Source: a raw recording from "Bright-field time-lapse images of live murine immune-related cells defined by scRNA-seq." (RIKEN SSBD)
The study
Single live mouse cells were filmed without labels, then isolated by an automated cell picker and profiled by single-cell RNA sequencing, which gave each cell its type. One set covers three cell lines (T cell, leukemia, hematopoietic progenitor), the other primary blood CD4+ T, CD8+ T and B cells.

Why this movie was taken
It is one of many recordings made to pair a cell's bright-field appearance over time with its sequencing-based type; it was not chosen for any event. This cell was assigned to the leukemia line; the lines were apparently imaged as a mixture (inferred from the file name). Nikon Ti2-E, 20x objective, one focal plane, greyscale transmitted light; brightness is optical contrast and depends on focus, not a reporter. 30 frames, 1 min apart, 0 to 29 min. The field is a 32 x 32 µm crop, enlarged 4x to 400 x 400 px (0.08 µm per pixel as shown; original 0.32 µm), with fixed contrast and no frames dropped or averaged. The crop appears re-centred on the cell in each frame, so travel cannot be measured. No treatment, stimulus or control is recorded; medium, temperature and substrate are unknown.

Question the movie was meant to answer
What do the outline, surface and internal texture of this cell look like over 29 min, and do they change?

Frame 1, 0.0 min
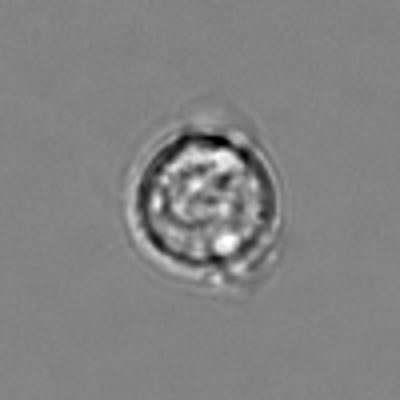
This is a single mouse leukemia-line cell, a blood-lineage cell that normally grows in suspension. In such cells, an actomyosin cortex under the plasma membrane pulls the surface toward a sphere, while local actin assembly pushes out ruffles, and brief detachment of membrane from cortex lets pressure inflate blebs. Inside, a large nucleus usually leaves only a narrow cytoplasm packed with mitochondria, vesicles and lipid droplets. Nothing is labelled, so refractive-index differences and focus make all the contrast. With no stimulus recorded, the movie asks how steady this cell's surface and contents are over half an hour; its leukemia identity comes from sequencing, not from its looks.

At the start the cell is rounded, about 11 µm across, with a continuous, sharply refracting margin that suggests an intact membrane under cortical tension. Its surface is not entirely quiet: beside a bright peripheral inclusion, a small, thin projection extends beyond the margin, and a fainter bulge lies on the opposite side. These could be a ruffle and a bleb, though attached debris is possible. A curved boundary around the mottled centre is probably the nuclear edge, and the inclusion may be a lipid droplet or vacuole. The cell looks viable and shows no sign of division, but one frame cannot settle either.

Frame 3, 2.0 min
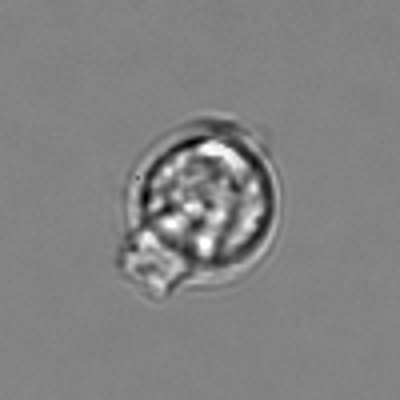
The cell is actively remodelling its surface: within about a minute it pushes out a broad projection, most likely an actin-driven ruffle or small lamella. At 1 min only a thin spike, with fainter material beside it, leaves the margin. By 2 min an angular, textured lobe about 5 µm wide extends 3 to 4 µm from that side, while the body stays round. Its corners and folds fit an actin-supported sheet better than a bleb, which pressure would usually make smooth and rounded. In neutrophil-like cells, free-standing actin sheets grow at about 12 µm per minute and last about a minute (PMC5614560), so the lobe could have replaced the spike rather than grown from it. A small spike on the opposite side at 1 min gives way to a faint, low cap by 2 min, so the surface changes in more than one place.

These changes weaken the earlier debris idea, but an attached, tumbling fragment remains possible, especially as the body's dark edge still runs between body and lobe. The bright inclusions and presumed nuclear boundary also look rearranged; cell rotation or a focus shift could explain this as well as organelle movement.

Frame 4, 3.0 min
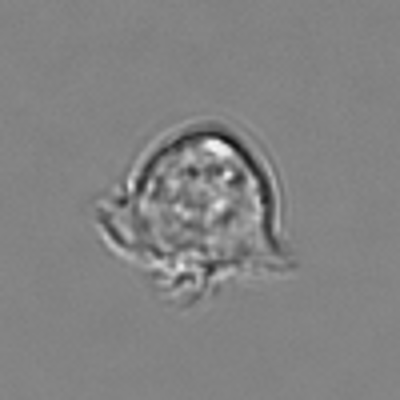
The cell has broken its round symmetry and now has a ruffling side opposite a smooth, rounded one, much like the front and rear of a polarised leukocyte. In one minute the single lobe gives way to a broad, folded margin about 16 µm across, with a curved sheet on one flank, a tapered point on the other and small folds between them. The dark body edge no longer closes on this side, so the protrusion is continuous with the cell, which makes the attached-debris idea very unlikely.

In other leukocytes, Rac and Arp2/3 drive branched actin at such a front, while RhoA and myosin II keep the rest contracted; that is probably happening here. The interior also loses contrast, especially near the ruffles, as expected if the cell is flattening and spreading, though a focus shift could contribute. Whether it adheres or crawls cannot be told, because the crop follows the cell.

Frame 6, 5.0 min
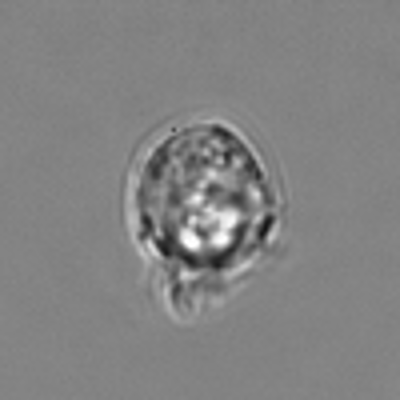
The cell withdraws most of its broad front and rounds up again, so the wide, spread shape at 3 min was a brief excursion, although protrusion stays on roughly the same half of the cell. Within one minute the 16 µm margin shrinks to a folded tuft on one flank, and the dark body edge closes into a near-circle about 12 µm across. Probably branched-actin assembly falls off and myosin-driven cortical tension pulls the thin sheet back; loss of a weak attachment could also release it.

Protrusion does not stop. By 5 min the body is slightly egg-shaped, and a looped lobe with a faint sheet beside it reaches about 4 µm out. The ruffling site has shifted along the margin but remains within the half that produced the first lobe and the broad front. Actin assembly may have moved there, or the cell may have rotated a little.

Bright granules now cluster near the base of this lobe. They may be vesicles or lipid droplets carried there, but a thicker, rounded cell also focuses light more strongly and a focus change could add to this, so organelle movement is unproven.

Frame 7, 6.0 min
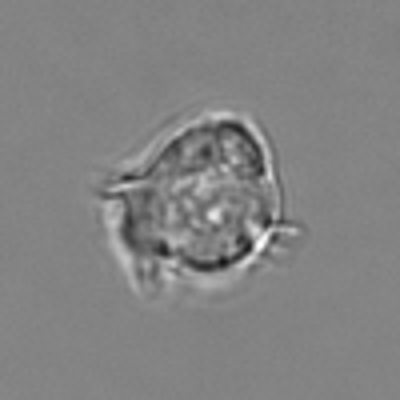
The cell spreads again, extending on opposite flanks at once, so protrusion is not confined to one front. Within a minute the egg-shaped body becomes angular. A tapered spike about 3 to 4 µm long leaves one side and a thinner one of about 2 to 3 µm the other, while a pale sheet with small folds runs along the margin where the looped lobe stood. Each spike could be a bundle of actin filaments or a thin ruffle seen edge-on. The margin runs nearly straight from the longer spike to the rounded apex, as if the cortex were under tension between them. Spikes held by the substrate would do this, but attachment cannot be seen.

The bright cluster noted at 5 min is gone, leaving one prominent spot in a finely mottled interior. Such rapid loss, and its return to the low contrast seen at 3 min, favours cell flattening or a focus change over granule transport. Dark-edged compartments now visible beneath the apex may be nuclear lobes or cytoplasmic folds.

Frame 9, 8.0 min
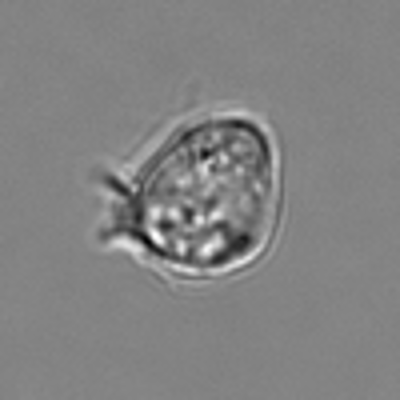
The cell pulls in its scattered extensions and concentrates protrusion at one end, returning to a polarised shape. By 7 min both opposing spikes have retracted and the pale sheet has shrunk to small ruffles. By 8 min a forked fan, about 3.5 µm long and 5 to 6 µm wide, leaves the narrow end of a smooth, egg-shaped body. Its two ribs may be sheet edges or actin bundles, with thin membrane between them. Cortical contraction probably smooths the rest while actin assembly persists here. The narrow end could instead be a contracted rear (uropod), because travel is hidden.

A dark spot beneath the apex keeps its place from 6 to 8 min, so rotation alone is unlikely to explain the lost spike. Bright granules reappear near the fan's base as the body rounds, as at 5 min. This repeat supports thickness or focus effects, though organelle gathering remains possible. The compartments under the apex have faded, making stable nuclear lobes less likely.

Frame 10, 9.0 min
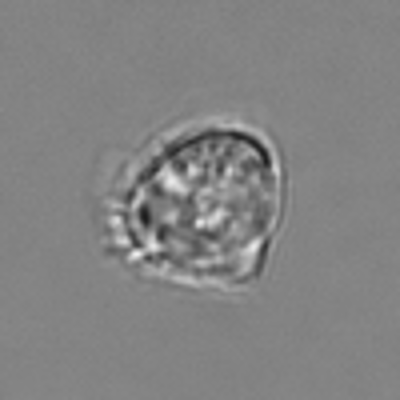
The cell weakens its single protruding end and starts a second protrusion on the other side of the lower margin, so activity is now divided between two places. The forked fan collapses within a minute to a row of small folds reaching about 2 µm, with a very faint sheet beside them. These folds still lie on the half of the cell that has carried most protrusions since 1 min. Meanwhile the neighbouring smooth flank flattens into a nearly straight, thin margin, ending in a new angular corner with a straight edge about 3 µm long. Probably actin assembly weakens at the fan and starts at this corner, while the margin across the cell, still a smooth dark arc, stays contracted. Actin sheets of neutrophil-like cells last only about a minute (PMC5614560), whereas a stable uropod would not normally disappear this fast, so that reading of the fan is now less likely.

The bright granules leave the fan's base as the flank beside them loses its dark edge, which again fits local thinning, though organelles may also move. The dark spot beneath the apex is no longer recognisable, so cell rotation or a focus shift could contribute this time.

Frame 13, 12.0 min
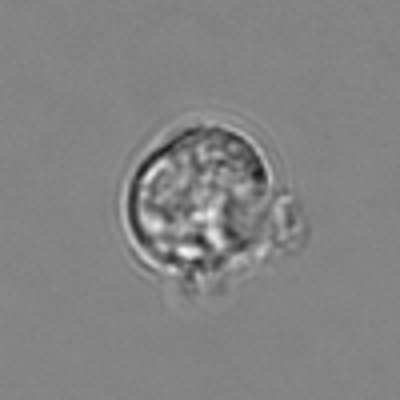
The cell reverses its active side: protrusion leaves the half that had carried it since 1 min and settles on the flank across the cell that began to extend at 9 min. By 10 min the folds at the old fan are gone and that side is smooth, while the new corner becomes a narrow, double-edged spike about 3.5 µm long. It broadens into a folded tuft at 11 min and a faint loop at 12 min. The rounded apex keeps its place, so a shift in actin assembly is more likely than rotation of the cell.

A small point on the old side at 11 min is gone a minute later, when the body is again nearly round, 11 to 12 µm across. A smooth, probably contracted margin now covers more than half of it, including the former protruding side, with ruffles and a pale sheet along the rest. Front and rear have therefore exchanged places within a few minutes, as happens in leukocytes whose polarity is weak.

Bright granules cluster away from the spike at 10 min, then near the ruffles at 12 min, so the earlier link between granules and protrusion bases is not consistent. Organelle movement and focus both remain possible.

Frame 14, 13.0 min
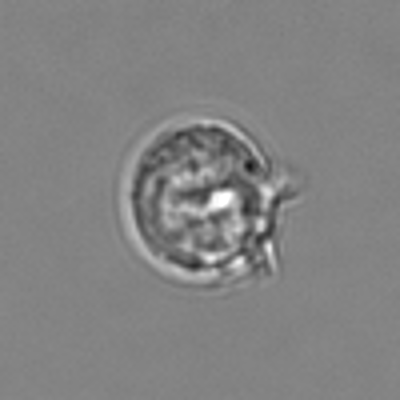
The cell gathers its protrusive activity onto the flank that has been active since 9 min, making its polarity clearer again. The small ruffles and pale sheet around the neighbouring margin withdraw within a minute, leaving it smooth. The faint loop gives way to a sharply folded rim about 8 µm long, with a tapered point of roughly 2 to 3 µm at each end. The rim curves slightly inward between the points, as a thin sheet would if stiffer actin ribs held its corners and membrane tension pulled the edge between them. A ruffle folding back on itself could look the same.

A dark spot beside this flank nearly keeps its place, so large rotation is unlikely. Even so, the bright granules near the margin are replaced by one central inclusion about 2 µm wide, and a curved inner boundary, possibly nuclear, becomes clearer. The whole rim also changes contrast, so a focus shift probably explains part of this, and granule transport remains unproven.

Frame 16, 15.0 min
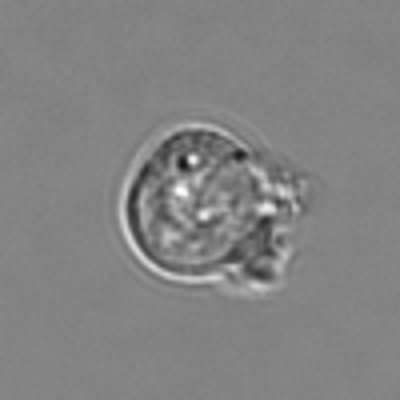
The cell keeps its protrusions on the same flank and enlarges them into a broad front, so this side has now stayed active for about six minutes although no single ruffle has lasted. The earlier run on the opposite half, from 1 to 8 min, was slightly longer. The enlargement is not steady: by 14 min the folded rim has collapsed to a compact, ribbed tuft and its lower point is gone, then within a minute ruffles spread over about 11 µm of margin, reaching roughly 3 to 4 µm out. Actin assembly probably stops and restarts locally while the smooth opposite side stays contracted. A dark spot lies at the junction between smooth and ruffled margin throughout. This argues against large rotation if it is an organelle, but it could be an optical effect where the margin changes.

At 15 min a curved edge separates the mottled, rounded interior from a smoother wedge at the front's lower end. The wedge may be actin-rich cytoplasm that excludes organelles, with the edge marking the nucleus or the thick cell body.

The large central inclusion is gone by 14 min amid coarse granularity, and a few discrete granules stand out at 15 min. Focus and organelle movement cannot be separated here.

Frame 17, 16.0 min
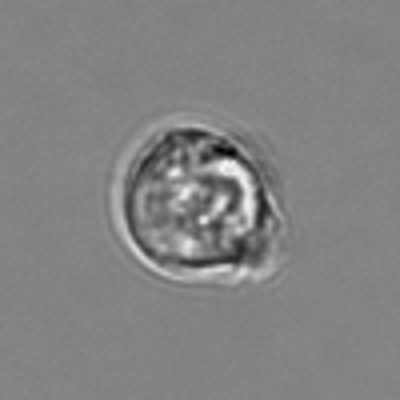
The cell pulls back most of its broad front but keeps protruding at the front's lower end, so the polarity survives in a narrower form. Within a minute the ruffles along the upper part give way to a smooth margin, leaving a faint, folded wedge about 6 µm wide and 2 to 3 µm long. A thin, nearly straight edge about 5 µm long runs to its tip, as membrane under tension would. The neighbouring lower margin also flattens. Probably actin assembly fades along the upper front while cortical contraction recovers the sheet.

Just inside the withdrawn flank, a bright crescent about 7 to 8 µm long appears. It could be the ruffle folded back over the cell, or the edge of a thicker, rounded body. A closing macropinocytic cup is possible, but no separate vesicle is visible. The dark spot beside it lengthens and granule contrast changes across the cell, so focus probably contributes.

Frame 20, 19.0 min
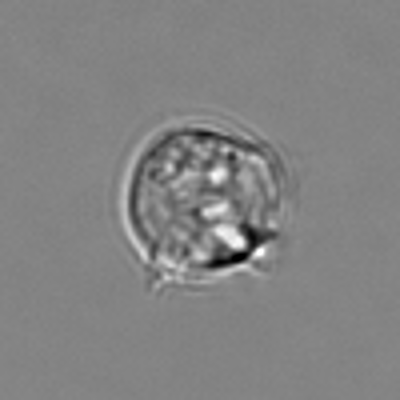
The cell keeps protruding on the flank active since 9 min, but the activity drifts along it to the lower end and then splits between two sites. At 17 min the flank reopens into a corner and a double-edged spike about 3.5 µm long, with the margin drawn inward between them. By 18 min this front has closed into a smooth arc, leaving one forked spike at its lower end. At 19 min that spike is replaced by a sharp, dark point 3 to 4 µm further up the flank, while a branched tuft about 2 µm long appears almost 10 µm away on the lower margin, which had been smooth. Actin assembly has probably started at this second site.

Behind the smooth arc lies a granule-poor crescent about 2 µm wide, still faintly visible at 19 min. It may be an organelle-free lamella seen from above, or a broad bleb filled by pressure.

The bright crescent of 16 min is gone by 17 min with no clear vesicle left, so a folded ruffle or focus effect now seems likelier than a macropinocytic cup. Bright bars inside rearrange every minute, so granule transport stays unproven.

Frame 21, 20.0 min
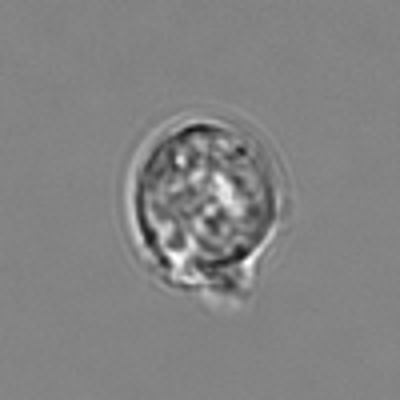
The cell gathers its split protrusions into one broad ruffle on the lower margin, and the flank that first extended at 9 min falls quiet. Within a minute the short point there is drawn in and that flank becomes smooth and rounded. The two sites of 19 min are replaced by a folded lobe about 7 µm wide, reaching 2 to 3 µm out with a fainter sheet beyond. Actin assembly probably spreads along the margin between them, or a new sheet replaces both, while cortical contraction rounds the rest. A straight edge from the smooth flank to the lobe's corner suggests membrane under tension.

A small dark spot near the upper flank nearly keeps its place, so large rotation is unlikely. The dark body edge opens at one end of the lobe, supporting continuity with the cytoplasm.

The granule-poor crescent is no longer distinct and mottling reaches the flank, as if a lamella or bleb had been withdrawn. The bright bars rearrange again, so focus still limits any claim of granule transport.

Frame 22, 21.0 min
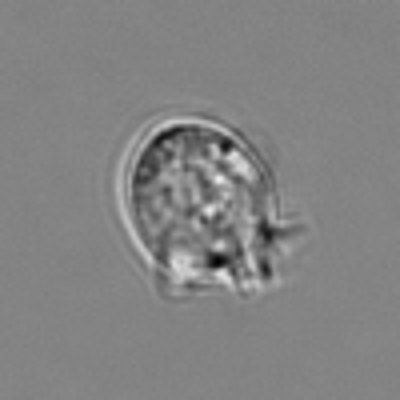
The cell expands its single ruffle into a broad front of about 13 µm, running from the lower margin to the lower end of the flank that had just gone smooth. Within a minute the folded lobe gives way to a flatter edge about 6 µm long, several narrow folds next to it, and a new tapered spike about 3 µm long on the flank, with a faint sheet below. That flank's quiet at 20 min was therefore at most a pause.

Actin assembly has probably spread along the margin, with the spike as a filament bundle or a ruffle seen edge-on. The rest stays a smooth arc, probably contracted, and the dark spot near the upper flank moves only about 1 µm, which argues against large rotation if it is the same spot.

The dark body edge disappears along much of the front, as if cytoplasm were flowing into it and the cell flattening. The opposite margin also changes contrast, so focus contributes, and the new dark spot near the lower edge cannot be called a vacuole.

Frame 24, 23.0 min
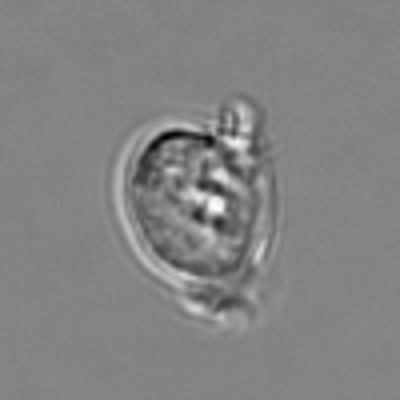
The cell dismantles the broad lower front of 21 min, then builds two separate protrusions, so its polarity is reorganised again. By 22 min the lower margin is smooth and bulging, and the body is nearly round. A folded projection about 4 to 5 µm long now leaves the upper flank. A minute later a stubby, round-ended lobe stands within about 2 µm of the same base but points toward the apex, either because the projection swung or because a new sheet replaced it. At the same time a new folded ruffle about 6 µm wide leaves the lower end, so the cell now spans about 19 µm from one protrusion to the other. Actin assembly probably faded and restarted at both sites while contraction rounded the rest. The lobe's blunt tip could be a bleb, but its inner ribs favour a folded ruffle.

At 22 min an inner edge encloses a lens-shaped zone under the lower margin; it may be a resorbed ruffle or a bleb over older cortex. By 23 min it is gone, and a granule-poor crescent under 2 µm wide links the two protrusions, recalling 18 min. Its recurrence makes a lamella or broad bleb plausible. Central bright spots strengthen, but focus could explain that.

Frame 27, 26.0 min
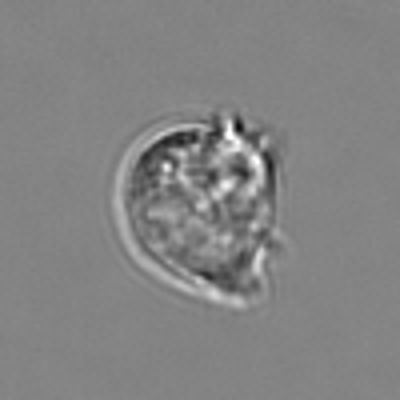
The cell keeps one side smooth and probably contracted while it rebuilds its protrusions along the flank it has favoured since 9 min, so the active side outlasts any single ruffle. By 24 min the blunt lobe and lower ruffle have merged into or been replaced by a low, wrinkled front about 12 µm long, and the lower end is rounded. This rapid loss of the lobe further weakens the bleb idea, since its place is taken by folds. At 25 min a narrow spike about 3 µm long leaves the lower end, probably an actin bundle or a sheet seen edge-on. A minute later the body tapers into a broad corner there, with a small notch above it and short points at the flank's upper end.

The dark body edge opens at the corner, so cytoplasm has probably filled the spike's base; tension toward an attachment could look similar. The crescent is no longer distinct by 24 min. The bright inclusions dwindle to a small spot near the smooth side, but focus may explain this.

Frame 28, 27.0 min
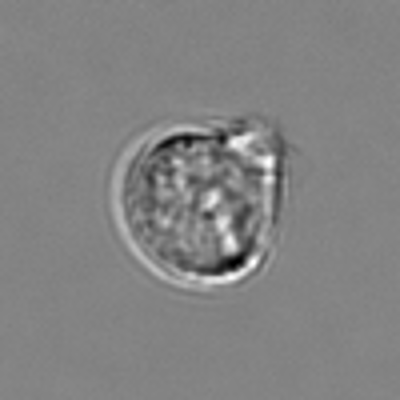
The cell withdraws its lower corner and concentrates protrusion at the upper end of the same flank, so the favoured side persists while the active site moves along it. Within a minute the tapered corner and the notch above it are replaced by a smooth, rounded end, and the short points at the upper end give way to a folded wedge about 4 to 5 µm wide. Actin assembly has probably strengthened there while cortical contraction pulls cytoplasm back from the corner. Such a quick, complete recoil means that any attachment holding the corner was weak or brief.

The flank below the wedge is now nearly straight for about 5 to 6 µm, as membrane under tension would be. A curved edge separates the wedge from the mottled body, as at 15 min, again suggesting a thin, actin-rich zone with few organelles.

The small spot near the smooth side is no longer distinct, and a row of bright bars lies deeper inside; rounding or focus could explain this without granule transport.

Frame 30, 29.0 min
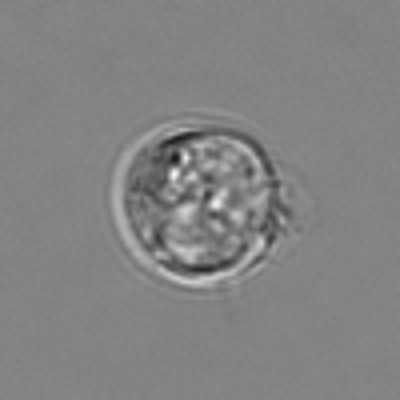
The cell ends the recording by spreading and then rounding up on the same favoured flank, so its shape keeps changing while its active side largely persists. By 28 min the folded wedge has been drawn into a smooth shoulder, and a thin, flat front about 10 µm long has opened below it, with small ruffles at both ends. The lower corner withdrawn at 27 min is therefore active again. A minute later the dark edge closes into a near-circle about 12 µm across, leaving short folds 1 to 2 µm long and a fainter sheet midway along the flank. Actin assembly probably shrinks to this patch while cortical tension rounds the rest.

Bright granules and curved inner boundaries sharpen as the cell rounds; nuclear lobes or folds are possible, but thickness and focus could explain them.

Over 29 min the cell shows no division or lasting loss of its margin. Its surface remodels every minute without a stable front. Its protrusions favour one half from 1 to 8 min, then mostly the opposite flank from 10 min on; migration remains untestable.

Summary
This leukemia-line cell behaves as a contractile sphere that repeatedly pushes out thin folds and pulls them back. Branched actin probably drives the folds and actomyosin tension the rounding, though no molecule was labelled. The cell begins nearly round, about 11 µm across, with small projections at 0 min. It extends a lobe by 2 min and a broad front by 3 min, then largely rounds up by 5 min. Spikes leave opposite flanks at 6 min, and a single fan forms at 8 min. Most of these early protrusions lie on one half of the cell. At 9 min a second site opens across from the fan, and from 10 min the active side has reversed: the old half is mostly smooth and probably contracted, while protrusions favour the opposite flank. The active site moves along that flank, spreads onto the lower margin at 19 to 21 min, and splits at 23 min. Broad fronts at 3, 15 and 21 min are each dismantled within about a minute. The cell ends nearly round at 29 min, about 12 µm across, with short ruffles remaining. It neither divides nor visibly breaks down.

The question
The movie answers the question clearly for outline and surface, but only partly for internal texture. The outline changes almost every minute, from nearly round (0, 29 min) to angular and spiked (6 min) or one-sided with a broad front (15, 21 min). The surface carries folds, spikes and faint sheets beside a smooth margin. In neutrophil-like cells such sheets last about a minute (PMC5614560), so successive frames may catch different sheets. The interior is mottled, with bright and dark inclusions and curved inner boundaries that rarely match from one minute to the next. Its contrast tends to fall when the cell spreads, as thinning would cause, but rotation and a single focal plane can also mimic such changes. Granule transport and nuclear shape therefore remain unresolved. One cell cannot show whether this behaviour distinguishes leukemia cells from the other lines. Other recordings of this line range from a smooth, dividing sphere to elongated cells with large fans.

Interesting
1. Protrusions favour one half from 1 to 8 min and then mostly the opposite flank from 10 min on, although individual ruffles seem to last only a minute or so. The cell may keep a polarity memory; amoeboid cells, including neutrophils, have one lasting about 2 min (PMC7877599), shorter than either run here, so it would need renewal. A weak attachment or local cue could also bias it. I am fairly confident of the preference and the reversal, but not of their cause, and rotation is not excluded throughout. Uncropped tracking with actin and myosin reporters, on adhesive and non-adhesive surfaces, would test this.

2. The cell alternates between spreading and rounding (3 to 5 min, 28 to 29 min). Actin assembly and contraction may alternate, or attachments may fail. Attachment is not required, since neutrophil-like cells build such sheets directly into the medium (PMC5614560). The shape changes are clear, but no regular rhythm can be shown in 29 min. Longer, faster recordings with Arp2/3 or myosin II inhibition would help.

3. Granule-poor wedges or crescents recur beside active margins (15, 18, 23, 27 min). They may be actin-rich lamellae that exclude organelles, or broad blebs at 18 and 23 min. Confidence is low to moderate because focus contributes. Z-stacks with membrane, actin and organelle labels would distinguish these.

